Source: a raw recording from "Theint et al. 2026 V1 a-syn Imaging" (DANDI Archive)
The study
Lewy body dementias involve alpha-synuclein aggregates in cortical neurons and impaired visual perception. Thy1-jRGECO1a mice received alpha-synuclein pre-formed fibrils or a control solution in primary visual cortex (V1) and were imaged awake through a cranial window over the following months.

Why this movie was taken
It is one of many recordings of spontaneous or visually evoked activity, not chosen for what it shows. Awake, head-fixed mouse 973, upper layers of V1, 4 months after injection; fibrils or control is not stated. Left: jRGECO1a fluorescence, a red calcium indicator that brightens when neurons fire; it does not report aggregates. Right: same field, dF/F over each pixel's 30th percentile in this clip, black 0% to white +60%; faint flickering grain is photon noise. By protocol, gratings in one of 8 directions were shown to the opposite eye for 1 s, then 3 s of gray; onsets and directions are not in the file. The clip is 59.6 s of a longer recording: 150 frames, 0.4 s apart, each averaging 4 raw frames, which blurs fast events. Frames were rigidly aligned and smoothed; motion in depth remains, bleaching is uncorrected. Pixels 1.1 µm.

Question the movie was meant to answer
What activity, if any, do neurons and their processes in this field show while gratings are presented, and where and when?

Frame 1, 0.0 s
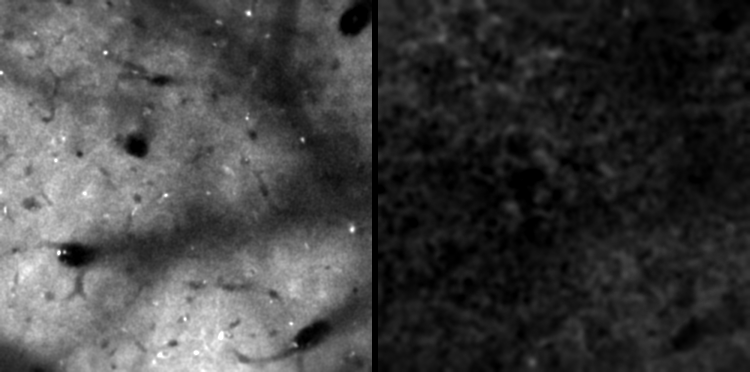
This is upper-layer visual cortex in an awake mouse, a felt of dendrites, axons and synapses threaded by blood vessels. The Thy1 promoter drives jRGECO1a mainly in excitatory pyramidal neurons. When one spikes, calcium enters through voltage-gated channels, binds the sensor and brightens it within tens of milliseconds; in Thy1-jRGECO1a visual cortex the signal after a grating response halves in about 110-180 ms (PMC6181368). Most fluorescence here is diffuse neuropil, where apical tufts from deeper cells mix with local and long-range axons, but a few small rings, cytoplasm around a sensor-poor nucleus, suggest that the plane grazes the top of layer 2/3. Plasma carries no sensor, so larger vessels appear as black ovals and capillaries as thin dark branches, while the broad dim bands are probably shadows of surface vessels. The small steady bright puncta are probably sensor stored in lysosomes, as known for jRGECO1a (PMC4846379), or lipofuscin; they cannot be read as synuclein aggregates.

The gratings test whether orientation-tuned input recruits these processes, either together or in scattered subsets. At this moment the neuropil is mildly raised, about 6% above its usual low level across the field, with no soma or dendrite clearly active. Whether a grating is on is unknown.

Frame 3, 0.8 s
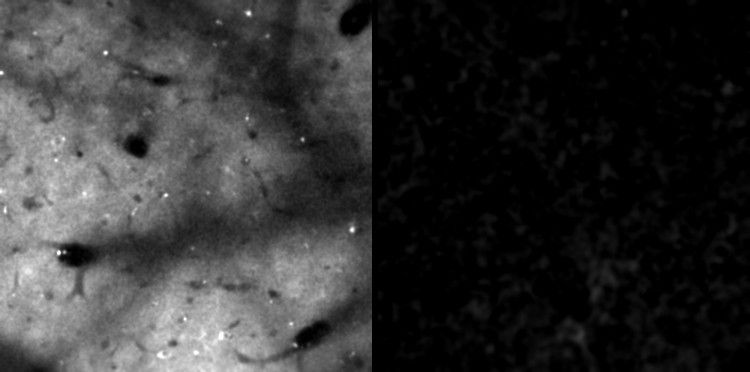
The neuropil is settling: the faint, widespread signal at the start fades within 0.8 s across almost the whole field, leaving dF/F nearly black. A drop this broad and fast would fit calcium being cleared from many dendrites and axons after weak shared activity, with pumps and exchangers lowering calcium and jRGECO1a releasing it. The preceding activity was not recorded here, so that is a guess. Some capillary segments also change in visibility, so a slight shift in depth may account for part of the fall.

The weak patches left in the lower neuropil, beside the vessels, are barely above the grain and do not form a traceable dendrite or soma. No neuron is visibly recruited, so the network is now quiet, as expected in a gray interval or with a grating that drives this field poorly; these frames cannot tell which.

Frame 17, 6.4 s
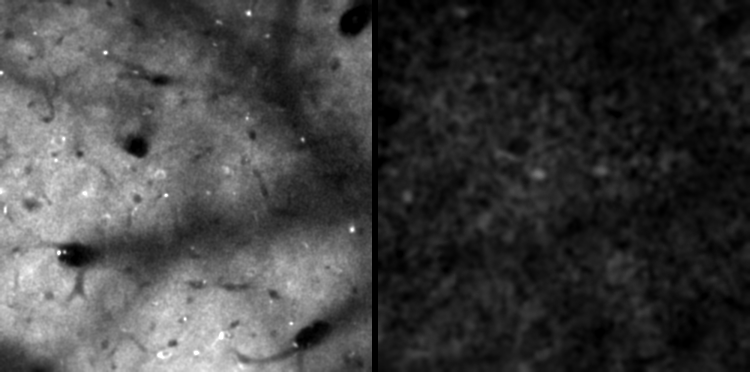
Several pyramidal cells fire almost together at 2.0-2.8 s, while the neuropil rises only weakly. At 2.0 s four soma-sized spots brighten within a frame or two: a ring-shaped cell diagonally below the round central vessel, a ring with a bright crescent beside a small dark vessel, a cell in the lower margin of the broad vessel shadow (about +44%), and one near the field's edge. A compact body flanked by bright puncta flares to about +70% for one frame at 2.4 s, and a spot below the central vessel peaks at 2.8 s. Nearly all have faded by 3.6 s.

Shared input to a scattered group would explain such a joint event, and a grating could supply it. However, the diagonal cell's ring is hardly visible at 0.8 s and sharp at 2.0 s, so movement in depth probably helps.

The diagonal cell brightens again at 6.4 s (about +28%), joined by another ring-shaped cell, so the active set partly changes. The neuropil rises modestly at 2.0, 4.0 and 6.4 s, from weak shared input or motion. Grating locking cannot be judged from so few events.

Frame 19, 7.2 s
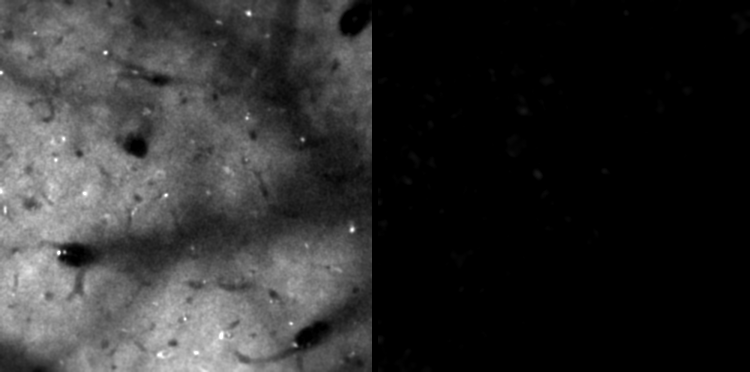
Two cells that were bright at 6.4 s remain active at 6.8 s, one strongly and its neighbour fading. A third soma-sized spot brightens near the central vessel shadow, and a fainter one lower in the field. Because these spots rise while the surrounding neuropil falls, they fit brief firing by individual pyramidal cells, without one input driving the whole field.

At 7.2 s almost all the neuropil drops about 5% below its usual baseline in a single 0.4 s step. Speed alone does not exclude calcium clearance, since jRGECO1a in these mice can halve in under 0.2 s (PMC6181368), but silencing should return the neuropil to its low level, hardly so far beneath it. Some capillary segments and small rings also change visibility and the shadows deepen, so the brain probably moved in depth, perhaps as the mouse moved. The two cells remain faintly above their surroundings, so their calcium may still be clearing.

This weakens my 0.8 s explanation: that broad fall could also have been largely movement.

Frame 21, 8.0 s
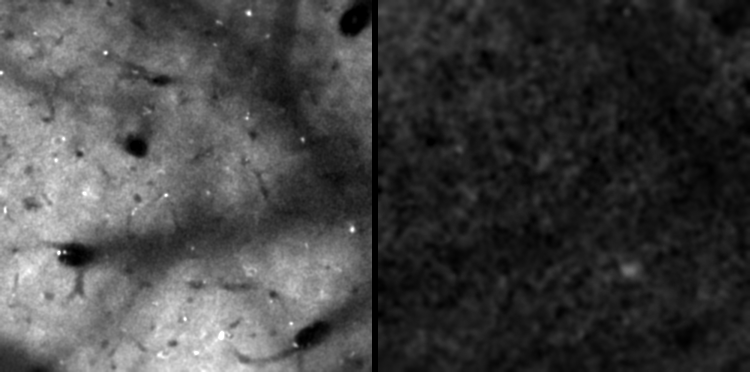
The neuropil returns above its usual baseline by 7.6 s, in one step and across nearly the whole field, then climbs further, from about +5% to +7%, at 8.0 s. The first step, the mirror image of the abrupt drop at 7.2 s, fits tissue moving back into the focal plane, so the dip should not be read as neuronal silencing. The further rise passes the earlier level and could include weak shared calcium entry.

Against this broad background, one neuron brightens at 8.0 s, below the broad vessel shadow. It was indistinguishable from its surroundings at 7.6 s and now reaches about +28%, three times the rise around it. A small ring in the raw image marks the same place, as expected of a soma with a sensor-poor nucleus. A brief spike burst is the likely cause, though a small residual depth shift could contribute. The earlier active cells no longer stand out clearly, so the active set has changed. One cell rising with the neuropil is what a grating might evoke, but a single coincidence cannot show it.

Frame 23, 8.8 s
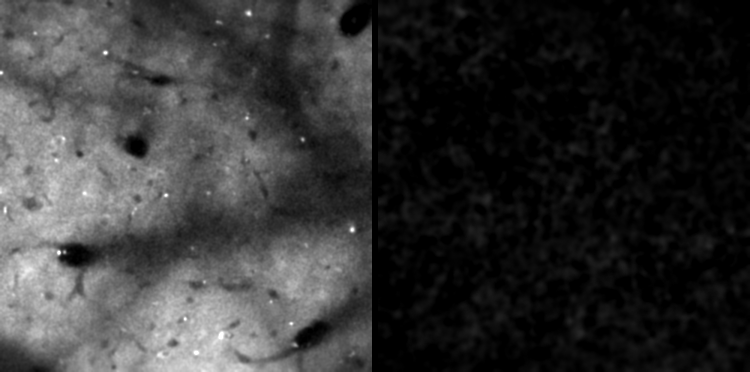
The neuron below the broad vessel shadow stays above its surroundings at 8.4 s, slightly dimmer, and is lost by 8.8 s. That course would fit a short spike burst followed by pumps and exchangers clearing calcium from the soma. The last step is ambiguous, though: its small ring in the raw image also fades at 8.8 s, so the cell may have partly left the focal plane before its calcium was fully cleared.

The neuropil eases down slightly at 8.4 s, then drops to or below baseline almost everywhere by 8.8 s. Some capillary segments change visibility in the same step, as at 7.2 s, so another small brain movement in depth is the likelier main cause, although fading weak shared activity may contribute. This makes my 8.0 s reading less secure, because the same movement could have helped bring that soma into view. No new soma or dendrite is recruited, and nothing here indicates a grating response.

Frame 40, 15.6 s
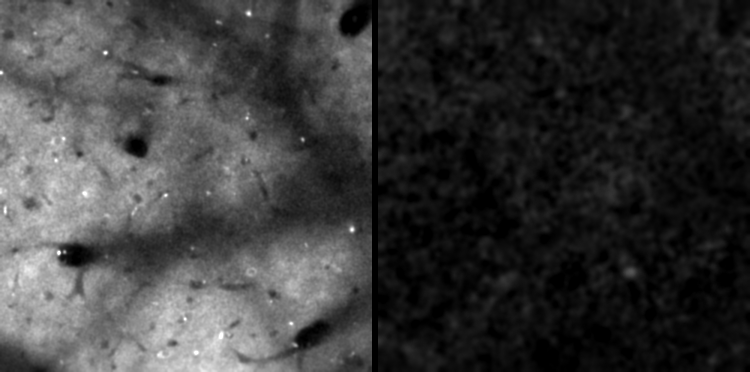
A few neurons keep firing one at a time, while the neuropil shows only brief swells. A spot below the round central vessel rises for one frame at 9.2 s, and the compact body flanked by bright puncta flares at 14.0 s (about +40%). A soma-sized spot below the broad vessel shadow rises at 11.2 s, is almost lost at 12.0 s and returns at 15.6 s, where a small ring marks it. It is probably the neuron from 8.0 s; repeated short spike bursts would explain this, although its visibility also depends on depth. At 12.0 s a different ring-shaped cell, to one side of the central vessel, brightens instead (about +21%).

The neuropil falls below baseline at 10.0-10.4 s and again at 14.8 s, and at 13.2 s mostly on one side of the field, as expected if the brain tilts as well as shifts. An elongated patch beside a thin capillary rises at 14.4 s; it could be local dendritic activity or an out-of-focus cell, but movement of the nearby shadow is also plausible.

The neuropil swells at 4.0, 8.0 and 11.6 s are about one 4 s stimulus cycle apart. That is suggestive, but movement could share the beat.

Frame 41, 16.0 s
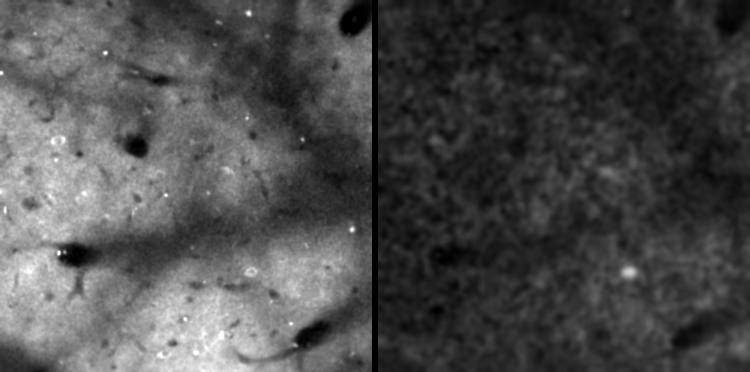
The neuron below the broad vessel shadow is now firing strongly, and this is its clearest event so far. Its soma was already rising at 15.6 s (about +20%) and reaches roughly +50% dF/F at 16.0 s, while its ring-shaped cytoplasm sharpens in the raw image. The likely cause is a spike burst continuing across both frames, with calcium accumulating faster than it is cleared.

The tissue also moved: some capillary segments change visibility, and the ring to the side of the round central vessel becomes complete. That second cell rises too, to about +22% against +9% around it, so it may be firing or coming into focus. Movement may therefore enlarge both signals, although the first neuron gains far more.

The neuropil rises about 11% across the field, its largest swell so far, while larger vessel lumens stay dark. Shared input is possible, but refocusing could produce the same one-step rise. Together with the swells at 4.0, 8.0 and 11.6 s it keeps close to a 4 s beat, as expected if each grating drives the field, or if each grating makes the mouse move.

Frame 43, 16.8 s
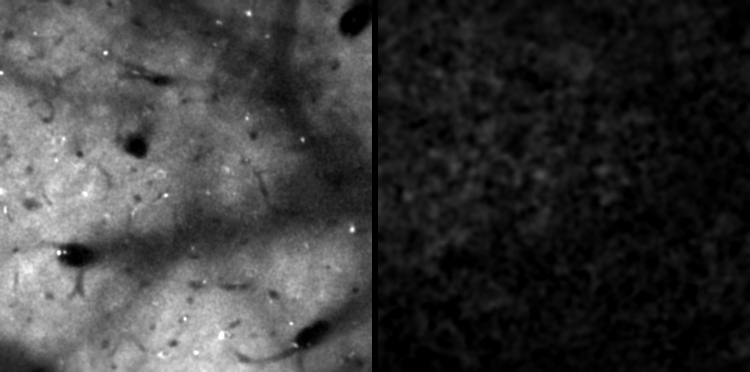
The strongly active neuron below the broad vessel shadow loses nearly half its signal by 16.4 s and cannot be distinguished from the neuropil by 16.8 s. The end of a spike burst, with pumps and exchangers clearing calcium, could explain the whole fall, since jRGECO1a in these mice decays quickly. Its ring in the raw image also fades, however, as does the ring of the cell to the side of the round central vessel, which was moderately bright at 16.0 s. Both somata may have partly slipped out of the focal plane, so calcium decay and defocus cannot be separated.

The neuropil eases slightly at 16.4 s, then drops by 16.8 s, most on the side containing the active neuron, while some thin capillaries sharpen. That uneven drop fits the tilting brain movement suggested at 13.2 s better than a coordinated silencing. A weak patch near a thin capillary outlasts the soma, but is too faint and too close to the vessel to call dendritic firing.

As the first neuron is lost, the ring-shaped cell diagonally below the central vessel starts to rise at 16.8 s (about +17%), through firing or the same shift in depth. The compact body among bright puncta flares for one frame at 16.4 s.

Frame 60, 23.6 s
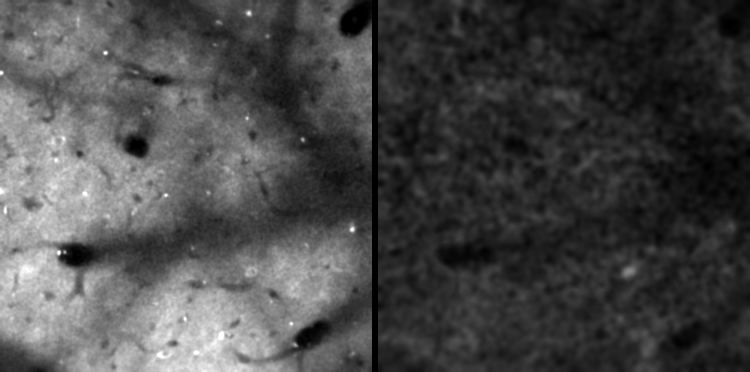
Individual pyramidal cells keep taking turns while the brain moves in depth. The ring-shaped cell diagonally below the round central vessel, faintly raised at 16.8 s, stays near +25-30% from 17.2 to 18.4 s and is almost gone at 19.2 s, when the ring to the side of that vessel is active. So long a plateau suggests repeated spiking or a slow drift through focus. A ring just below the vessel follows at 21.2 s. The last two stand out against falling neuropil, which favours local firing. The spot near the field's edge at 18.0 and 22.4 s sits on a steady bright punctum, so it is probably movement.

The neuron below the broad vessel shadow is raised at 20.4 s (about +19%) and again from 23.2 s, reaching +32% at 23.6 s, as the neuropil swells by 10% around the dark lumens. The ring beside the central vessel sharpens now without a matching rise, so its brightening at 16.0 s was probably more than focus.

This neuron's peaks at 16.0, 20.4 and 23.6 s, and the neuropil's at 16.0, 20.0 and 23.6 s, fall near a 4 s beat. That matches the stimulus cycle, although a movement made at each grating would produce the same spacing.

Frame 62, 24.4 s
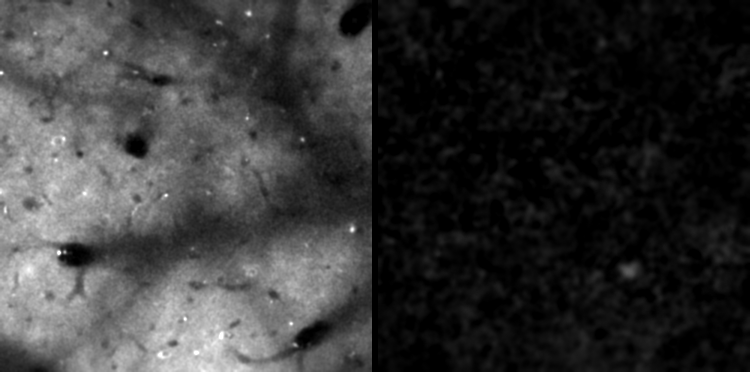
The neuron below the broad vessel shadow keeps raised calcium while the tissue around it goes quiet, the best evidence yet that its signal is its own. Its soma dims somewhat from 23.6 to 24.0 s, then holds at about +22% at 24.4 s, and its small ring stays visible in the raw image, unlike at 16.8 s. Further spikes are the simplest reason: at the decay known for this sensor, an isolated burst at 23.6 s should have largely cleared by now. Refocusing alone would not easily explain a soma that outlasts its neuropil.

The neuropil falls in two steps, from about +10% to near its usual baseline by 24.4 s. Fading shared input and movement in depth both remain possible.

Two compact spots appear for one frame at 24.0 s: the ring beside the central vessel, and the body flanked by bright puncta, which reaches about +34%. Either could be a brief burst, or a passing shift in focus. With grating onsets unknown, the neuron's activity could be a tuned response or spontaneous firing.

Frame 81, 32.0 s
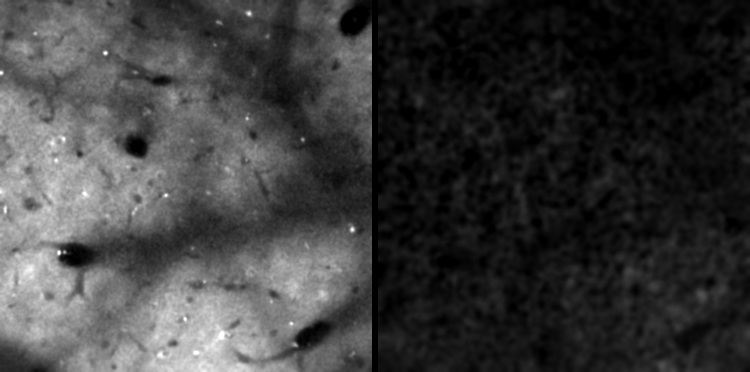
Two neurons fire clearly in this interval, at different times. The ring-shaped cell to the side of the round central vessel jumps to about +32% at 25.2 s while almost the whole neuropil is below baseline, falls to +12% at 25.6 s, then peaks again at 26.4 s (+36%) and fades by 27.2 s. Two short spike bursts about 1.2 s apart would explain this; the surrounding tissue does not rise, and the rapid falls suit this sensor.

The neuron below the broad vessel shadow is lost by 25.6 s, then returns at 27.2 s, peaks at 27.6 s (+28%) and lasts to 28.4 s. At 27.2 s it rises before the neuropil does, which favours firing over refocusing. It is only weakly raised at 32.0 s (about +16%).

The compact body flanked by bright puncta flares to about +60% at 29.2 and 30.4 s, each for one frame, against dark neuropil. It has no clear ring, so a brief burst and a passing focus change both fit.

The neuropil swells at 28.0 and 31.6-32.0 s, again near a 4 s beat, and dips at 25.2 and 28.8-30.8 s, probably with movement.

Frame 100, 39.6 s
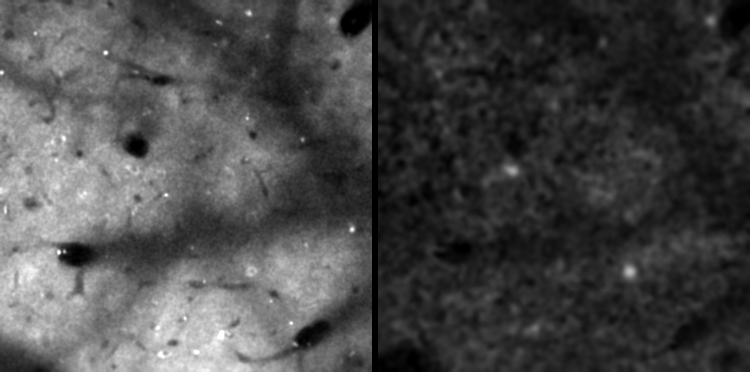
Several neurons become active in turn, and at 34.4 s one shows a likely dendrite. While the neuropil is near baseline, a soma-sized spot beside a thin capillary rises to about +30%, with a straight thin process running roughly 100 µm up to it. Spikes travelling back from the soma into a dendrite could produce this. The process is gone one frame later while the soma is still raised, so a tilt bringing the dendrite briefly into the plane remains possible. Another compact cell, near a vessel shadow, rises with it at 34.4 s, peaks at 35.6 s (+48%) and fades by 36.4 s, one of the interval's strongest events.

The neuron below the broad vessel shadow is raised at 34.4 s and again at 36.0 s, lost by 38.4 s, then reaches +44% at 39.6 s. The cell just below the round central vessel, briefly active at 37.6-38.0 s while neuropil is low, brightens with it (+39%), both well above a broad neuropil rise of about 10%. Shared input would explain this, but refocusing may amplify it.

The 36.0 and 39.6 s events fit a 4 s cycle, whereas 34.4 s does not. So many recurrences argue against a narrowly direction-tuned response, if gratings drive this cell.

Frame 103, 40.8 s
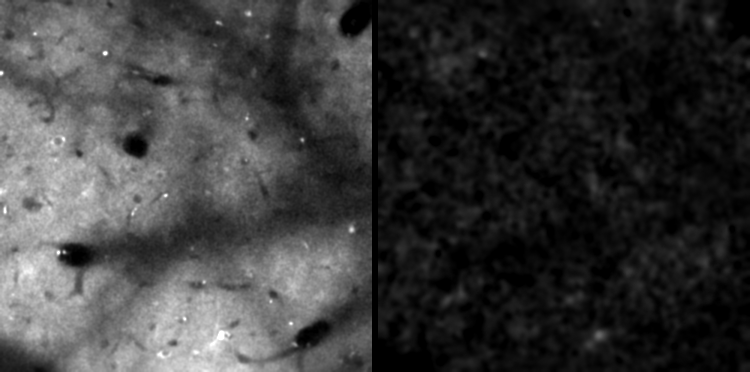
Two pyramidal cells stay active together for at least two frames, as the neuropil makes its largest swell so far. At 40.0 s the soma just below the round central vessel reaches about +58%, as expected if spikes add calcium faster than it is cleared, while the neuron below the broad vessel shadow holds near +48%. The neuropil rises about 12%, so shared input is likely, perhaps a grating response or arousal. However, the tissue's fine structure also changes more here than at any earlier time, so body movement and better focus may enlarge all three signals.

The two cells then part. The soma near the vessel falls to about +22% by 40.4 s and its raw ring fades; clearance could be that quick in these mice (PMC6181368), but the lost ring points to defocus too. The other keeps about +38%, and is nearly lost by 40.8 s as the neuropil drops back to about +4%. A ring to the side of the round vessel does not rise meanwhile, so the event is selective. The last faint spot, lower in the field, lies on steady bright puncta and is probably movement. Neither cell's offset can be timed precisely against a grating.

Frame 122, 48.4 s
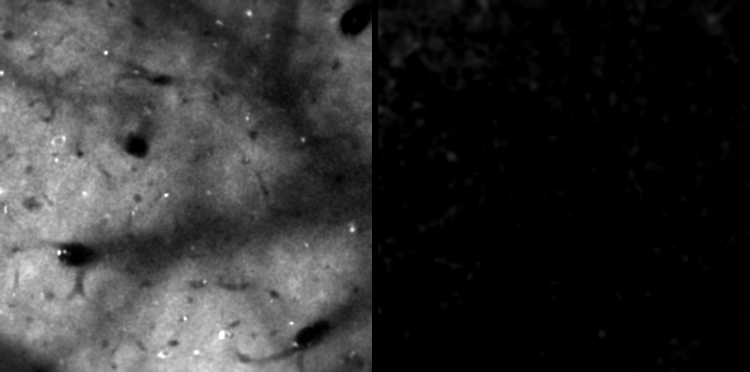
A scattered group of pyramidal cells becomes active together at 41.6-42.0 s, soon after the brain's strongest movement. The cell in the lower margin of the broad vessel shadow reaches about +45%, with the diagonal ring-shaped cell (+25%), the crescent-bearing ring beside a small dark vessel, and a soma near the field's edge. The same four rose together at 2.0 s, when the tissue's fine structure looked different, which favours shared input over one recurring focal plane, though focus may help. The neuron below the shadow is hardly raised.

Just before, at 41.2 s, a punctum-filled soma shows a thin process about 70 µm long that crosses a capillary. It is plainly a dendrite, but half the field darkens in the same frame, so tilt may have exposed it without firing.

The ring to the side of the round vessel fires at 42.8-43.6 s (+30%) against low neuropil. The crescent-bearing cell stays raised until about 47.6 s, more as in a lasting depth shift than a burst, and the shadow-margin cell returns at 45.6 s (+43%).

The neuropil peaks at 44.0 and 47.6 s and dips at 48.4 s. The peaks keep the 4 s spacing; these cells do not.

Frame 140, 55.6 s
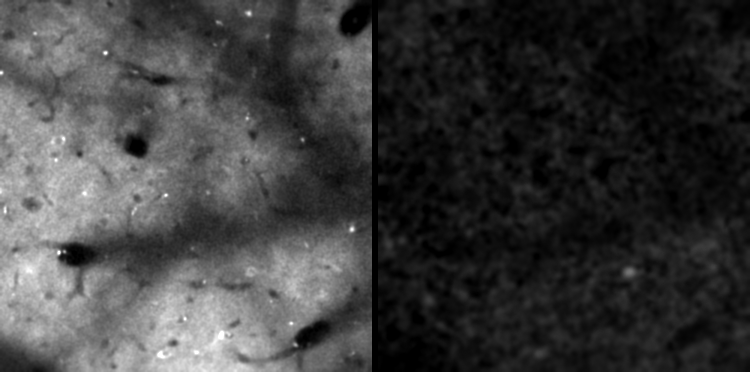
The neuron below the broad vessel shadow becomes active again by 55.6 s, after more than 10 s with little signal. Its ring has returned in the raw image and it reaches about +28%, well above the 5% neuropil rise, so a spike burst is likely, with refocusing perhaps enlarging it. This lies 16 s after its 39.6 s event, a multiple of the 4 s cycle, but its silence in the intervening cycles, whether real or a loss of focus, shows that it does not respond every time.

The neuropil recovers to near baseline at 48.8-49.2 s, then makes its deepest fall of the clip, about 7%, at 50.0 s. It recovers on one side at 50.8 s and across the field by 52.0 s. That recovery makes bleaching a minor part and favours movement or tilt.

At 52.8-53.2 s the ring-shaped cell in the shadow's lower margin rises again (about +37%), together with the crescent-bearing cell, its partner at 2.0 and 42.0 s. A faint streak beside it may be a process or a shifted shadow edge. The ring to the side of the central vessel shows a smaller rise at 50.4 s, and a spot below that vessel outlasts falling neuropil at 54.4 s, hinting at local firing.

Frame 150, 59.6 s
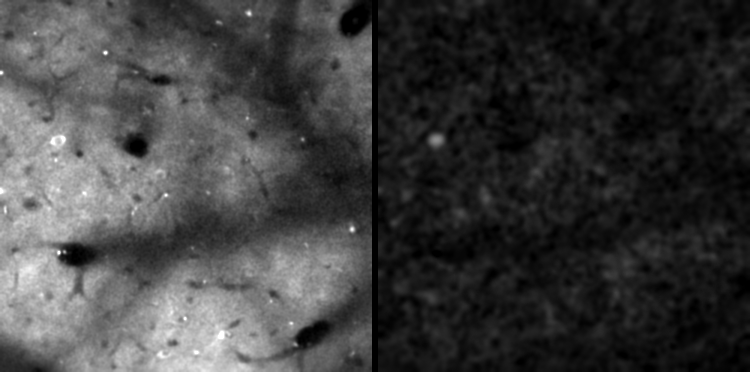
Individual pyramidal cells are still firing in turn as the clip ends. The neuron below the broad vessel shadow is hardly raised at 56.4 s as the neuropil drops, then stays about 16-22% above baseline from 57.2 to 59.2 s. It stands out at 58.4 s against low surroundings, which suggests repeated small spike bursts. By 59.6 s it is nearly lost in the neuropil and its ring has faded.

A compact spot below and to one side of the round central vessel flares to about +35% at 58.8 s, then fades through +24% to +18% over two frames, as clearing calcium would, though it lacks a clear ring. The ring-shaped cell to the side of that vessel brightens sharply at 59.2 s (+34%) and holds at 59.6 s, while the diagonal ring rises more weakly at 59.2 s. Firing is likely in both.

The neuropil peaks at 56.0 and 59.2-59.6 s. Across the clip its swells have returned about every 4 s, matching the stimulus cycle, as have those of the neuron below the shadow. Other somata fire sparsely without such timing. Whether the rhythm is visual drive, movement at each grating, or both cannot be separated here.

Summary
Excitatory pyramidal neurons carry jRGECO1a here. Spikes admit calcium and brighten the sensor, then pumps and exchangers clear it. The plane probably grazes upper layer 2/3, where a few ring-shaped somata, with sensor-poor nuclei, lie in a felt of dendrites and axons.

The neuropil swelled weakly across the whole field about every 4 s (for example at 8.0, 11.6, 16.0, 20.0, 23.6, 28.0, 40.0, 44.0 and 56.0 s), by roughly 4-12%. The neuron below the broad vessel shadow recurred on much the same beat, most strongly at 16.0 and 40.0 s (roughly +50%).

Other somata fired sparsely. The cell beside the round central vessel was active at 25.2, 26.4, 42.8 and 59.2 s (about +30-36%), often against dark neuropil. Four scattered cells rose together at 2.0 s and again at 41.6-42.0 s, and the shadow neuron paired with a soma just below the central vessel at 39.6-40.0 s. Thin processes appeared for a frame at 34.4 and 41.2 s.

Abrupt neuropil dips below baseline (7.2, 10.4, 14.8, 30.0 and 50.0 s) are better explained by brain movement in depth and tilt than by silencing.

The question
The movie answers this partly. Where: weakly throughout the neuropil, and strongly in a handful of scattered somata. When: the neuropil's rhythm has a period of 4.0 s, the protocol's stimulus cycle, with each swell lasting about 1 s, like a grating. Two other mice and another recording of this one, all viewing gratings, show a rhythm near 4 s; one recording without gratings does not, but neither does one with gratings at 6 months. Stray light is an unlikely cause, because the rise grows with sensor brightness and is smallest in vessel lumens. Neuropil in mouse V1 is known to follow gratings more reliably than somata do (PMC5519560). So activity tied to the gratings is likely, but not proven: the tissue's fine structure also shifts on the 4 s beat, as if the brain moved with each grating, and the diagonal ring-shaped cell is brightest in the opposite half of the cycle, which fits alternating focus or a response after the grating. The shadow neuron's beat is not clearly separable from that of the neuropil. The other bright somata show no clear 4 s timing. Direction tuning cannot be judged without onsets and directions.

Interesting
First, one neuron dominates. The shadow neuron recurs far more often than its neighbours, in most stimulus cycles up to 40 s, perhaps through broad tuning, high excitability or sensitivity to arousal. I am fairly confident that it fires, since its calcium outlasted falling neuropil at 24.4 s, but unsure why. Stimulus logs and volumetric imaging would test this.

Second, a small group may share input. The same four somata rose together at 2.0 and about 42.0 s, and two of them again at 53.2 s, though the tissue's fine structure differed at the first two times. A common preferred grating or a brain state could explain it, but depth changes could too, and three occasions are few. Many repeats, compared with shuffled event times, would tell.

Third, gratings may move the mouse as well as drive its cortex. The largest neuropil swell, at 40.0 s, came with the largest structural shift. Arousal or running might link the two; optical artefact is at least as likely. Recording running and pupil size, with a calcium-insensitive second fluorophore to correct for depth, would separate them.

